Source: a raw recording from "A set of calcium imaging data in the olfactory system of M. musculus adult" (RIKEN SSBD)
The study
The authors use in vivo two-photon GCaMP imaging in adult mice at several levels of the olfactory system (sensory neurons, their axon terminals in glomeruli, mitral/tufted cells) to compare activity during nasal airflow and during odors.

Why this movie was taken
It is trial 4 at airflow rate 50 (probably mL/min) in field posterior4, one of a series repeating trials at different rates (50, 200 and 300 are listed). It films mitral/tufted cell dendrites in olfactory bulb glomeruli; the GCaMP variant is not recorded. Both panels show the same 509 x 509 µm field (1.99 µm per pixel). Left: fluorescence, gray, fixed contrast. Right: dF/F against the mean of 0-9 s, blurred: black no change, red +30%, yellow +80%, white +150% or more, blue -25%, cyan -50%. There are 104 frames, 0.429 s apart, from 0.0 to 44.2 s of a 45 s recording, as a 3-frame running mean. Stimulus times are not recorded; onset near 13 s is only inferred from sampled trials of the series, and the end is unknown. There is no breathing trace and no motion or bleaching correction. The scan cannot resolve single sniffs; fast flicker or banding may be aliasing.

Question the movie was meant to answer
Does glomerular dendrite fluorescence change during nasal airflow at this rate and, if so, where, when and in which direction?

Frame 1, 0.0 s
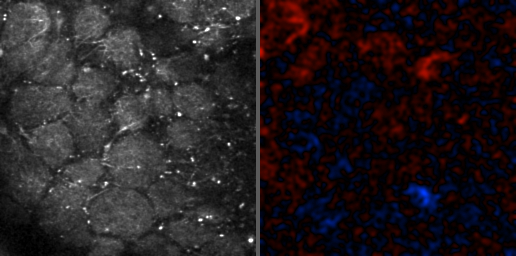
Each rounded patch here is an olfactory bulb glomerulus, where the apical dendrite tufts of mitral and tufted cells meet the axon terminals of sensory neurons that, in mice, mostly share one odorant receptor. The tufts fill many glomeruli with fairly even GCaMP fluorescence, the largest being over 100 µm across. Darker seams between them probably hold unlabelled juxtaglomerular cells, and the bright strands look like dendrites entering or skirting the tufts.

Sensory glutamate depolarizes the tufts, and calcium enters through voltage-gated channels and NMDA receptors. Periglomerular and short-axon cells can inhibit the tufts or their inputs. Sensory neurons also respond to mechanical force in other work, to differing degrees (PMC13116878), so airflow alone might excite some glomeruli, while recruited inhibition or altered respiratory drive might lower calcium in others. The experiment tests this at the lowest listed rate.

The network is now in its baseline period, without a field-wide response. Most tufts sit near their 0-9 s mean, but a few differ: calcium signal is about 10-15% above it in a large corner glomerulus and in a small one across the field, and about 10% below it, nearer 20% in the core, in a glomerulus beside the largest tufts. These patches probably reflect ongoing, perhaps breathing-linked activity, although slight tissue movement could contribute along the bright dendrites.

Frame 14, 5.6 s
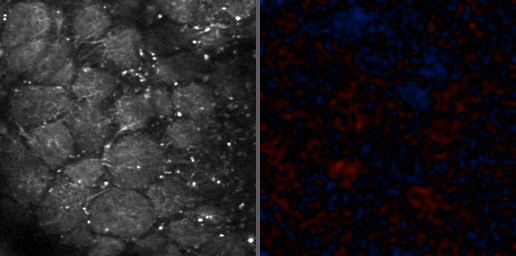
The glomerular network is still fluctuating on its own, and its tufts do not all move together. Calcium signal sags slightly across many glomeruli from about 1 to 4 s, then returns near the mean by 5.6 s. A central group stays slightly above its mean around 1.7 s while its neighbours fall, and part of it dips near 4.7 s as they recover. The glomerulus beside the largest tufts, about 10% low at the start, climbs gradually to slightly above its mean, and a small glomerulus between large tufts is modestly raised at 5.6 s.

The broad sag, only about 4% on average, could reflect a shared drop in breathing-linked input or arousal, or a slight focus shift. The offsets that follow individual glomerular borders fit local activity better: mitral and tufted cells of one glomerulus share input and are electrically coupled, so they probably rise and fall together. These swings set the level that any airflow response must exceed.

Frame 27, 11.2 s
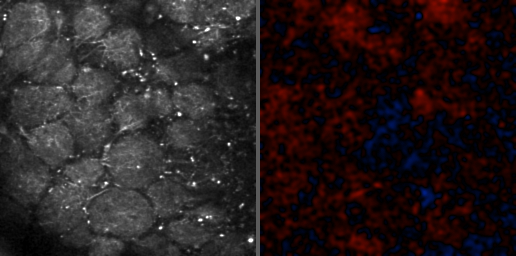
The glomerular network goes through a slow, shared upswing before the inferred airflow onset, so this is probably spontaneous. From 6.4 to 8.6 s, calcium signal rises modestly across many tufts, mostly by less than 30%, then partly subsides by 11.2 s. The timing differs between glomeruli: a tuft cluster near the dark tissue edge is strongest at about 7.3 s, whereas two adjoining glomeruli on the far side of the field stay raised until about 10.3 s. One of these had been below its mean at 5.6 s.

The large central glomerulus and the tuft above it do not join in, dipping slightly below their means by 9.4 s, while a small glomerulus beside that upper tuft swings from low to raised. Such opposite changes in neighbours argue against a uniform brightness drift. Breathing or arousal may set the shared upswing, with differing sensory input or interglomerular inhibition producing the local differences, but slight focus shifts remain possible. Part of this rise falls inside the 0-9 s reference, which makes the earlier sag look slightly deeper.

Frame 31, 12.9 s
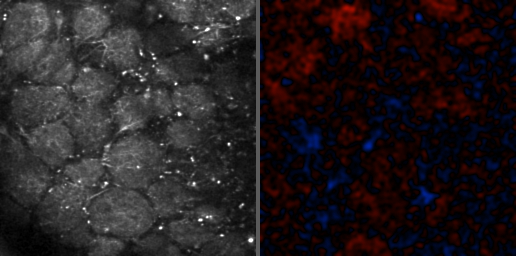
The glomerular network is still drifting tuft by tuft just before the inferred airflow onset, without a shared response. The clearest changes are two decreases. In a glomerulus on the densely packed side, with a bright dendrite at its edge, calcium signal goes from slightly raised at 11.2 s to below its mean from about 12.0 s, deepening to roughly 5% low by 12.9 s. The glomerulus beside the largest tufts, which had been raised until about 10 s, slips about as far below its mean. Meanwhile the large central glomerulus recovers from its dip to around its mean or slightly above. Two adjoining corner glomeruli rise until about 12.4 s and then partly subside, while a small round one nearby stays about 10% up.

Such opposite changes suggest local shifts in sensory drive or periglomerular inhibition, although the movie cannot separate these. The narrow dip along the dendrite bundle beside the central glomerulus could instead be slight movement. Because these changes mostly begin by 12.0 s, they are probably spontaneous; the averaging blurs timing by about one frame, and the onset itself is uncertain.

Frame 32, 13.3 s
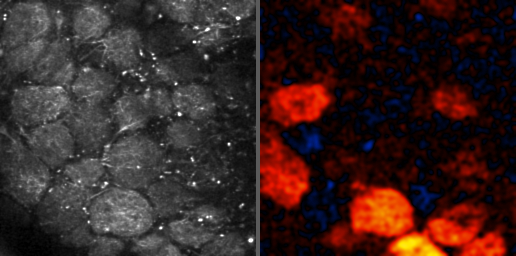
A selected set of glomeruli now switches on together, the first response here that clearly exceeds the spontaneous swings. Calcium signal jumps within one frame step throughout whole tufts: to about 65% above the mean, 80% in places, in a glomerulus cut by the field edge, a little over 40% in the large one beside it, and around 25-35% in two corner neighbours and two glomeruli on the densely packed side. A smaller, separate one rises more weakly, to about 15%. The large central glomerulus stays near its mean, and the glomerulus already low at 12.9 s remains low, so that dip is not new inhibition.

Borders this sharp, without visible tissue shift, argue for synchronized sensory drive depolarizing the coupled tufts of particular receptor channels. The timing fits the inferred airflow onset, and other trials of this field rise at the same moment, so the event is stimulus-locked rather than a chance sniff. Mechanosensitive sensory neurons could be the source, but trace odor in the air or a sniff triggered by it is also possible. Frame averaging probably understates the size and steepness of the rise.

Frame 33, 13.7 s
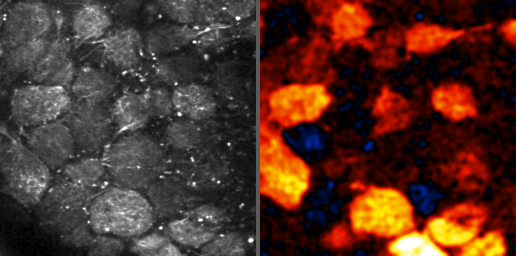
The airflow-timed response is both strengthening and recruiting more glomeruli. Calcium signal in the edge-cut glomerulus reaches roughly 130-150% above its mean and climbs to about 50-80% in the other strongest responders. The weak, separate one rises to about 40% above its mean, as do a round glomerulus near the opposite field edge and a tuft at the far margin, neither of which had responded at 13.3 s. A dim glomerulus, silent at 13.3 s, also jumps by over a third, and signal extends along its tapering, dendrite-like process. The tuft above the large central glomerulus rises more modestly, by about 20%.

Receptor channels probably differ in sensitivity or delay, and calcium accumulates as input continues. Line-by-line scanning and frame averaging could create part of this apparent sequence.

The central glomerulus still does not join. The glomerulus low since 12.9 s and one beside the strongest responders sink only slightly further, to roughly 5-10% below their means. The earlier dip began before onset, but its deepening now could include lateral inhibition through periglomerular or short-axon cells; reduced tonic input remains possible.

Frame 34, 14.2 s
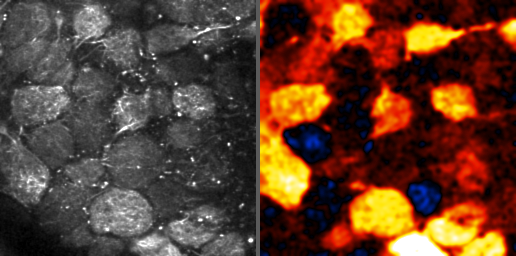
The response is levelling off in the large glomerulus beside the edge-cut one, while most other channels are still climbing. The large glomerulus gains little, to roughly 80%, whereas one corner neighbour reaches about 100% and the packed-side responders about 65-75%. The round glomerulus near the opposite field edge and the dim one with the tapering process climb from about 40% to around 65-85% above their means. The edge-cut glomerulus now exceeds 150% through most of its visible tuft. These differences probably reflect each channel's input strength and delay, plus GCaMP kinetics.

The tuft above the large central glomerulus reaches about 45% above its mean, highest along its bright dendrites. Signal also strengthens in the tapering process, consistent with spikes carrying calcium into apical dendrites. A few neighbouring glomeruli rise weakly, to about 30%.

The two low glomeruli fall further, to about 10% below their means and around 15% in their cores, beside strongly active neighbours. Growing lateral inhibition would fit better than tissue shift, but suppression of mitral and tufted calcium elsewhere mostly follows reduced glutamate input (PMC8059884). The central glomerulus still stays near its mean, so suppression is selective too.

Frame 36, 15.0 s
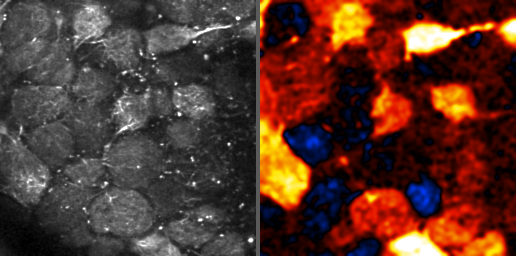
The glomerular response is splitting into brief and lasting channels. Calcium signal falls steeply in the large glomerulus beside the edge-cut one and in one early responder on the densely packed side, from about 65-80% above the mean to roughly 20-30% within two frame steps; the two corner neighbours follow about one frame later. The edge-cut glomerulus stays near or above 150%, and the dim one with the tapering process climbs from around 80% to about 130-140%, along with signal in that process.

Such opposite courses argue against bleaching, focus drift or a simple stop of all input. Firing has probably dropped in the brief channels, through adapting sensory neurons or feedback inhibition of their terminals and tufts, while drive persists in the others.

Suppression also spreads: the first two glomeruli are now about 8-15% low, and signal dips mildly in tufts between large responders and at two field edges. Lateral inhibition would fit, but lost tonic input remains possible.

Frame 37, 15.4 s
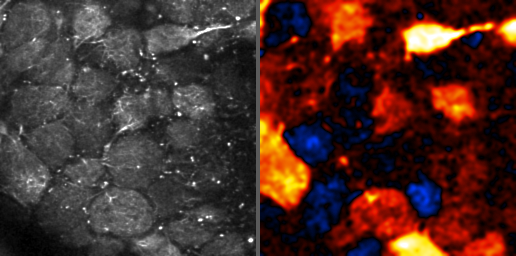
Calcium decline is spreading through the responding glomeruli, while a few channels hold their activity. The edge-cut glomerulus, which I grouped with the lasting responders, falls from about 150% to roughly 100% above its mean, so response durations look graded rather than split into two classes. The tuft above the large central glomerulus drops from about 40% to near 20%, and the weak, diffuse rise across the packed side fades toward the mean. A large packed-side glomerulus declines more slowly, from about 70% to 55%. The dim glomerulus with the tapering process still holds around 120-140%, as does much of the tuft at the far margin.

Receptor adaptation or presynaptic inhibition has probably cut input by different amounts, with GCaMP decay smoothing the fall.

The suppressed glomeruli stay low, and the dip between responders widens slightly. One remains low although its adjacent responders are waning, so inhibition, if responsible, either outlasts their peak or comes from farther away; lost tonic input also fits.

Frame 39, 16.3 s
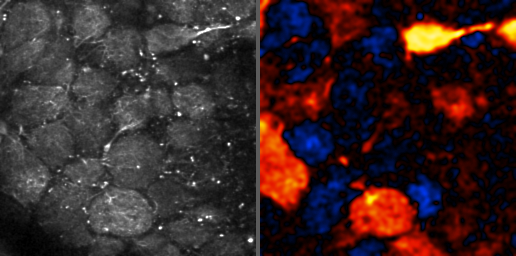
The large glomerulus beside the edge-cut one is becoming active again while most other responders wind down. Its calcium signal climbs from roughly 25-30% to 35-40% above the mean throughout its tuft. Meanwhile the edge-cut glomerulus drops from about 100% to about 25%, and the large packed-side responder falls from 55% to below 40%. My "brief" label at 15.0 s was therefore premature for this tuft. The same dip and rebound recur at this moment in the repeat trials at this rate, so the rebound is locked to the stimulus; renewed sensory drive or release from feedback inhibition could explain it better than a chance sniff.

Even the dim glomerulus with the tapering process now declines, to about 80-100%, so the lasting channels are also losing drive. The tuft above the central glomerulus returns nearly to its mean.

Some tufts that were weakly raised cross below their means, while the established suppressed glomeruli stay low. This could reflect inhibition outlasting fading excitation, or reduced tonic input. The narrow rise along the dendrite bundle beside the central glomerulus may be slight movement.

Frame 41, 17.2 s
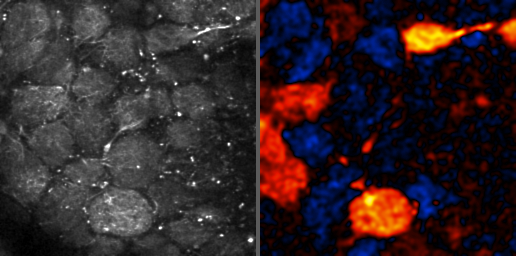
The network is entering a second, narrower phase in which two tufts regain activity as other responders lose it. The large glomerulus beside the edge-cut one continues its rebound to about 45-50% above its mean. A packed-side glomerulus that was only about 15% up at 16.3 s reaches about 25%, and nearer 40% in parts of its tuft. Meanwhile the edge-cut glomerulus and the round one near the opposite field edge fall almost to their means, and the large packed-side responder drops from just under 40% to about 25%.

Renewed input to particular channels, or their escape from feedback inhibition, would fit this selectivity. General release from inhibition fits less well, because suppressed neighbours stay low and dips of up to about 10% broaden in tufts next to the recovering packed-side glomerulus and beside the dim one. Those dips could be lateral inhibition from the rebounding tufts or lost tonic input. The dim glomerulus and its process decline gradually, to about 60-70% and 30%, so their drive probably persists in part.

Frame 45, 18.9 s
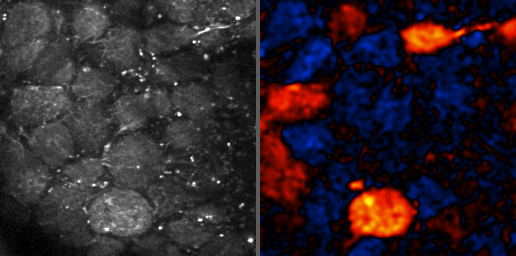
Calcium activity is now holding in a few tufts and draining from others, while a shallow depression spreads through the middle of the field. The large rebounding glomerulus stays about 45% above its mean, and the recovered packed-side one holds just over 20%, so both probably receive continuing input. The round glomerulus near the opposite field edge, almost back to its mean at 17.2 s, rises faintly to roughly 10-15%, so it too may be regaining some drive.

The large packed-side responder sinks to about 15%, and the dim glomerulus, with its process, falls from about 60-70% to 40-50%. This steady loss over nearly two seconds suggests waning input more than GCaMP decay alone.

Several central tufts dip 5-10% below their means, and an elongated packed-side tuft sits about 12% low. Broad interglomerular inhibition or reduced tonic input could explain this. A dip this shallow could include bleaching or focus drift, but most of these tufts also fall in the repeat trials, which favours a stimulus-locked decrease. The narrow rise along the dendrite bundle fades without the central glomerulus changing, consistent with slight movement.

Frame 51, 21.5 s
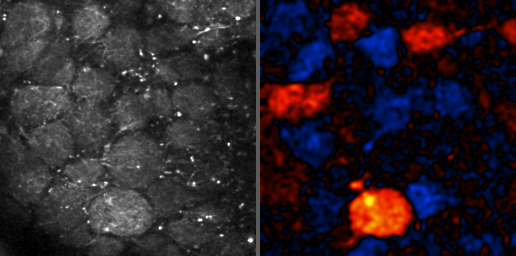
The network is settling into a sustained pattern in which a few receptor channels stay active while the slower responders keep running down. The large rebounding glomerulus holds its calcium signal at just over 40% above the mean, and the recovered packed-side one stays near 20%, so both probably still receive sensory input. The round glomerulus near the opposite field edge stays weakly raised, at about 12-16%. The dim glomerulus and its process drop to roughly 20-25% and below 10%, and the large packed-side responder sinks to about 5%, consistent with fading drive.

The shallow depression becomes more selective. It deepens to about 10-15% in the tuft between the round and dim glomeruli and in one beside the large rebounding glomerulus, and the elongated packed-side tuft stays about 12% low, while some tufts between the packed side and the centre return to their means. This patchiness weakens a bleaching or field-wide focus-drift explanation and fits local inhibition, although lost tonic input remains possible. The new narrow dip along the central dendrite bundle may be slight movement.

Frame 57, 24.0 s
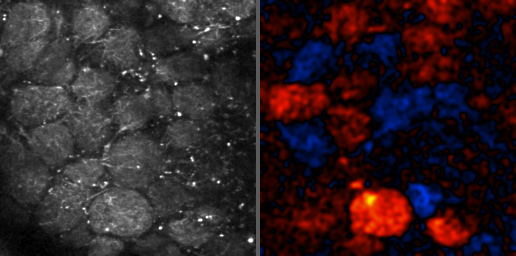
The network is reshuffling again, and the airflow probably ended near 23 s. From about 23.2 s, calcium signal rises again throughout a corner glomerulus that was among the first to respond at 13.3 s and had been near its mean since about 16 s; it reaches roughly 20-25% by 24.0 s. The tuft between it and the large rebounding glomerulus stays about 12-15% low, so this is not a general release from inhibition. The same re-activation recurs in repeat trials at this rate, and at higher rates sustained responses collapse from about 23 s, so an airflow-offset response fits better than a chance sniff.

Two adjoining tufts next to the steady packed-side glomerulus rise more slowly, to about 10%, as does a small edge-cut glomerulus that had ignored the onset. Meanwhile the large rebounding glomerulus eases to about 30%, the packed-side one to 17% and the dim one with its process to 10-15%.

The suppressed tuft between the round and dim glomeruli partly recovers, consistent with easing lateral inhibition or returning tonic input. Yet the central depression persists and extends into a small adjoining tuft, so suppression is shifting rather than simply ending.

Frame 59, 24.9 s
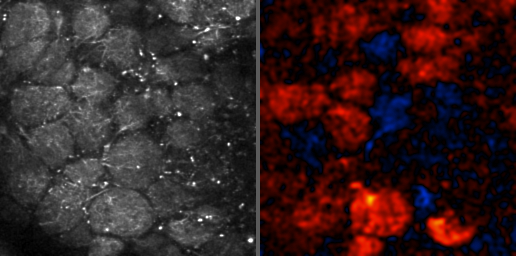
The network is going through a modest, widely shared upswing as suppression loosens. Over about a second, calcium signal in the two adjoining tufts beside the steady packed-side glomerulus climbs from about 10% to 15-18% above their means. A small glomerulus cut by the same field edge as the strongest early responder, and distinct from it, rises from about 10% to 25%, while that responder stays silent. In the far corner region the dim glomerulus regains about 15-20%, and a separate tuft next to it, which had ignored the onset, reaches about 20%.

At the same time, the elongated packed-side tuft, about 12% low since 17-18 s, returns to its mean, and the central depression retreats to a smaller core. Because these rises recur at this time in the repeat trials, they probably form an airflow-offset response rather than arousal or spontaneous activity; sensory drive changing as flow stops, or eased interglomerular inhibition, could produce it.

The large rebounding glomerulus eases to about 23%, while the re-activated corner glomerulus stays near 25-30% and a few tufts remain low, which argues against uniform brightness drift.

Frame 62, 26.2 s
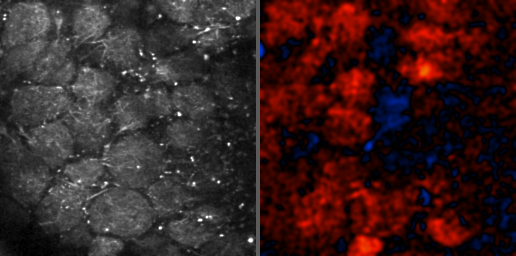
The network is handing activity over: its longest-lasting responder loses drive while a weak, shared upswing spreads. Calcium signal in the large rebounding glomerulus, in gradual decline since about 21 s, falls throughout its tuft from about 23% to 11% above its mean in 1.3 s, so its sensory input or firing is running out. The re-activated corner glomerulus beside it also eases, to about 16%. Loss of input after airflow offset would explain both, though adaptation may contribute.

The suppressed tuft between them returns to just above its mean, consistent with easing lateral inhibition or returning tonic input. Meanwhile the tuft next to the dim glomerulus climbs to about 35%, nearly half where bright dendrites converge, although it had ignored the onset; the dim glomerulus itself stays near 17-20%. The round one and the two adjoining packed-side tufts rise to about 15-20%, and the small edge-cut glomerulus to almost 30%. The tuft between round and dim recovers without either fading, which weakens the idea that they inhibit it. The central core stays about 5% low, so the upswing is not uniform drift.

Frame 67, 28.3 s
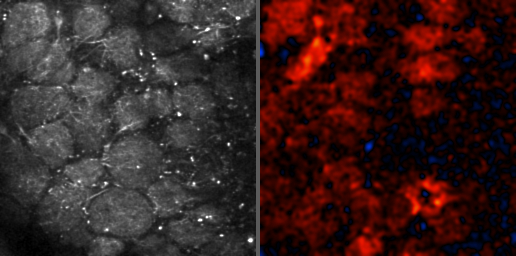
Previously suppressed channels are escaping suppression, and two overshoot into activity. The tuft between the large rebounding glomerulus and the re-activated corner one has risen steadily since 24 s, passes its mean near 26 s and reaches about 18%, over 30% around a small low spot. Its rise follows the fading of both neighbours, each now under 10%, which fits release from lateral inhibition. The overshoot suggests fresh sensory drive or post-inhibitory rebound; the low spot could be unevenly driven dendrites or slight movement.

The tuft above the large central glomerulus, the core of the central depression, climbs from about 5-8% low to just above its mean, while the fan-dendrite tuft stays near its mean until 27.0 s and then rises slightly above it.

The elongated packed-side tuft gains activity too, from about 13% to 30% above its mean, together with its bright dendrite. Two nearby packed-side tufts fade to about 12%, and the tuft beside the dim glomerulus eases from its peak near 27 s, so activity is being redistributed rather than rising globally. Both overshoots recur in other trials, so they probably follow airflow offset rather than a chance sniff.

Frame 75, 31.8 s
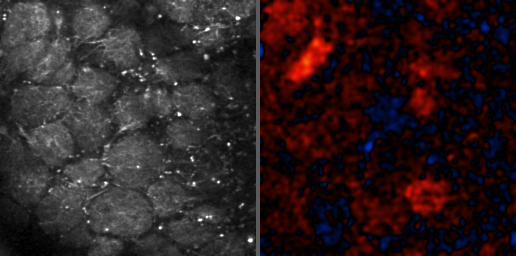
The tuft above the large central glomerulus is slightly suppressed again, so its recovery at 28.3 s was only temporary. Between 28.8 and 30.0 s its calcium signal drops to about 5% below the mean, then partly recovers by 31.3 s and sinks again slightly. The small glomerulus beside it does the opposite at first, climbing from about 10% to just over 20% by 29.6-30.5 s before easing. This pair also diverged before the inferred airflow onset, so the opposition could belong to ongoing activity, but swings this small do not establish it. Lateral inhibition by short-axon or periglomerular cells would fit, as would independent inputs. The dip continues along the dendrite bundle, but that spot was already low, so movement may contribute.

Elsewhere the shared upswing is ebbing: the small edge-cut glomerulus falls from about 20% to 5%, the dim one to about 3%, and the tuft next to the dim one to about 15%. The elongated packed-side tuft stays about 30% above its mean, and the formerly suppressed tuft holds near 15% as its low spot fills, so drive persists in only a few channels.

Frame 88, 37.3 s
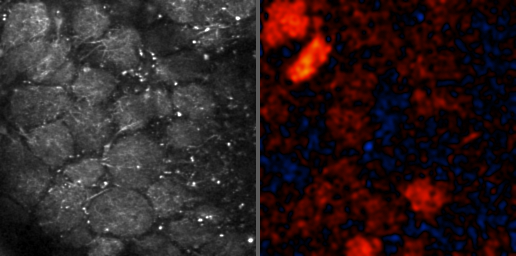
Late activity is concentrating in a few receptor channels rather than returning the network to baseline. The elongated packed-side tuft strengthens from about 30% to 35-40% above its mean by 34.3 s and holds there, so it probably still receives strong sensory input. Its large corner neighbour roughly doubles its rise, from about 12% at 34.3 s to 20% at 35.6 s and 25% by 37 s. The small glomerulus cut by the field edge, not the strong early responder beside it, climbs from near its mean to about 20% from 33 s. These staggered onsets argue against one airflow-offset response and fit later sniffs or spontaneous drive to separate channels. The packed-side glomerulus that had been suppressed during the airflow also rises to about 12-14% near 35 s, then falls back to its mean within two seconds.

The tuft above the central glomerulus recovers briefly near 32.6 s, sinks about 5% low by 35.6 s, then partly recovers. Its small neighbour fades and returns without mirroring it reliably, so independent inputs look likelier than direct mutual inhibition.

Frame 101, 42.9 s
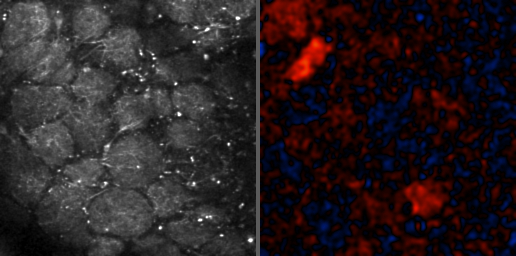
The network is winding down, though a few receptor channels still hold drive. The elongated packed-side tuft stays near 35-40% above its mean until about 40 s, then eases to roughly 25%, while its large corner neighbour fades from about 25% to 12%. The small edge-cut glomerulus peaks near 26% at 38-39 s and falls to about 6% by 42.9 s. These staggered declines suggest separate loss of input, while the formerly suppressed tuft, still about 15% up, keeps its drive.

Spontaneous-looking events continue. By 40.3 s a tuft with a fan of bright dendrites rises with them to about 20%, then subsides over two to three seconds, as a burst of input would. The tuft above the central glomerulus stays slightly low to 39.9 s, recovers by 41-42 s and dips slightly again. Its small neighbour rises around 39-40 s, but their opposition is too irregular to establish mutual inhibition.

The timing of this late activity differs between repeat trials, unlike the rise at 13.3 s and the changes from about 23 to 28 s, so these individual swings are probably ongoing activity rather than responses to airflow.

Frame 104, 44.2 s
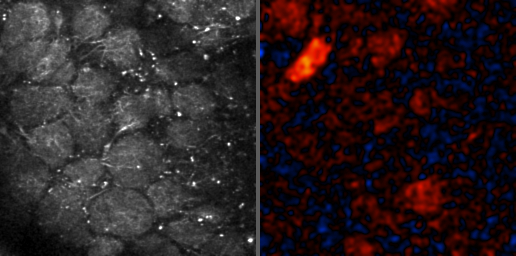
The network ends the recording still active, so my "winding down" at 42.9 s was premature. The elongated packed-side tuft regains calcium signal step by step, from about 26% to 35% above its mean, and about half in its core, so its sensory drive has probably strengthened again. The tuft with the fan of dendrites also rises again, to about 10%, while the formerly suppressed tuft holds near 14%.

The tuft above the central glomerulus stays slightly low until 43.3 s, then reaches its mean or just above by 44.2 s. Its small neighbour rises with it, to about 10%, which further weakens mutual inhibition and fits shared or independent inputs. These modest changes are similar in size to the spontaneous swings seen before onset.

Overall, the movie supports a fast, selective excitation of certain glomeruli near the inferred airflow onset, weaker decreases of about 5-15% elsewhere, and a second reorganization from about 23 s that probably follows airflow offset. Repeat trials share these timings. Without stimulus and breathing records, they still cannot separate mechanosensory drive from trace odor or altered sniffing.

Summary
Each glomerulus gathers the apical tufts of mitral and tufted cells, which share sensory input and electrical coupling. Calcium therefore tends to rise or fall throughout a tuft, and inhibitory interneurons can shape it across glomeruli. From 0 to 12.9 s, individual tufts drifted spontaneously, mostly by less than 15%. At 13.3 s a selected set switched on together; by 13.7-15.0 s several reached 65-140% above their means and the edge-cut one 150% or more, while the large central glomerulus stayed silent and a few neighbours sank about 10-15%. From 15 s the responses diverged: most declined by 17 s, the dim glomerulus with its process faded over about ten seconds, and the large glomerulus beside the edge-cut one dipped, rebounded from about 16 s, held near 45% until about 21 s and then declined. From about 23 s a corner glomerulus that had answered the onset fired up again, several tufts silent at onset rose, and suppressed tufts recovered, two of them overshooting by 28 s. Activity then moved among a few tufts, and the elongated packed-side tuft was still about 35% up at 44.2 s.

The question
Yes for fluorescence, partly for its cause. Dendritic fluorescence rises abruptly at 13.3 s in about seven glomeruli across the field, with at least four more by 13.7 s, and peaks between 13.7 and about 15 s, well above the baseline swings at 0.0-12.9 s. Decreases are weaker, about 5-15% (15.0 and 17.2 s). One began before onset in this trial, but the same glomeruli also fall after onset in repeat trials, so a stimulus-linked decrease is likely, though not necessarily inhibition: elsewhere, mitral and tufted suppression mostly follows reduced glutamate input (PMC8059884). The second change, from about 23 to 28 s, also recurs in repeats, and at higher rates sustained responses collapse near 23 s, so it probably follows airflow offset. The smaller swings after about 30 s do not recur. Airflow excites many glomeruli in other work (PMC13116878), but without stimulus or breathing records the movie cannot separate mechanosensory drive from trace odor or altered sniffing.

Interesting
1. The large glomerulus beside the edge-cut one fell from about +80% to +30% by 15 s, then regained about half above its mean. The rebound recurs in all three repeats at this rate; in the sampled trials at 200 and 300 it is weak or absent during the airflow, and the tuft rises only afterwards. Flow-dependent feedback inhibition or input gating would fit, but the cause is unknown. Terminal imaging with breathing records would test this.

2. The dim glomerulus was recruited late and decayed slowly, and its tapering process and the far-margin tuft it points toward were also strongly active. They could share dendrites or similar receptor input. The shared activity is clear, but a connection is speculative, and low resting signal inflates dF/F. Single-cell dye filling and odor tuning would help.

3. The tuft between the rebounding glomerulus and the re-activated corner one stayed low until about 26 s, then overshot to nearly 20% and remained near 15% at the end. This could be post-inhibitory rebound or fresh input. It was also low at 0 s here, but the overshoot recurs in every other trial examined, so it is probably evoked. Blocking GABA receptors locally, or silencing short-axon cells, would test inhibition.

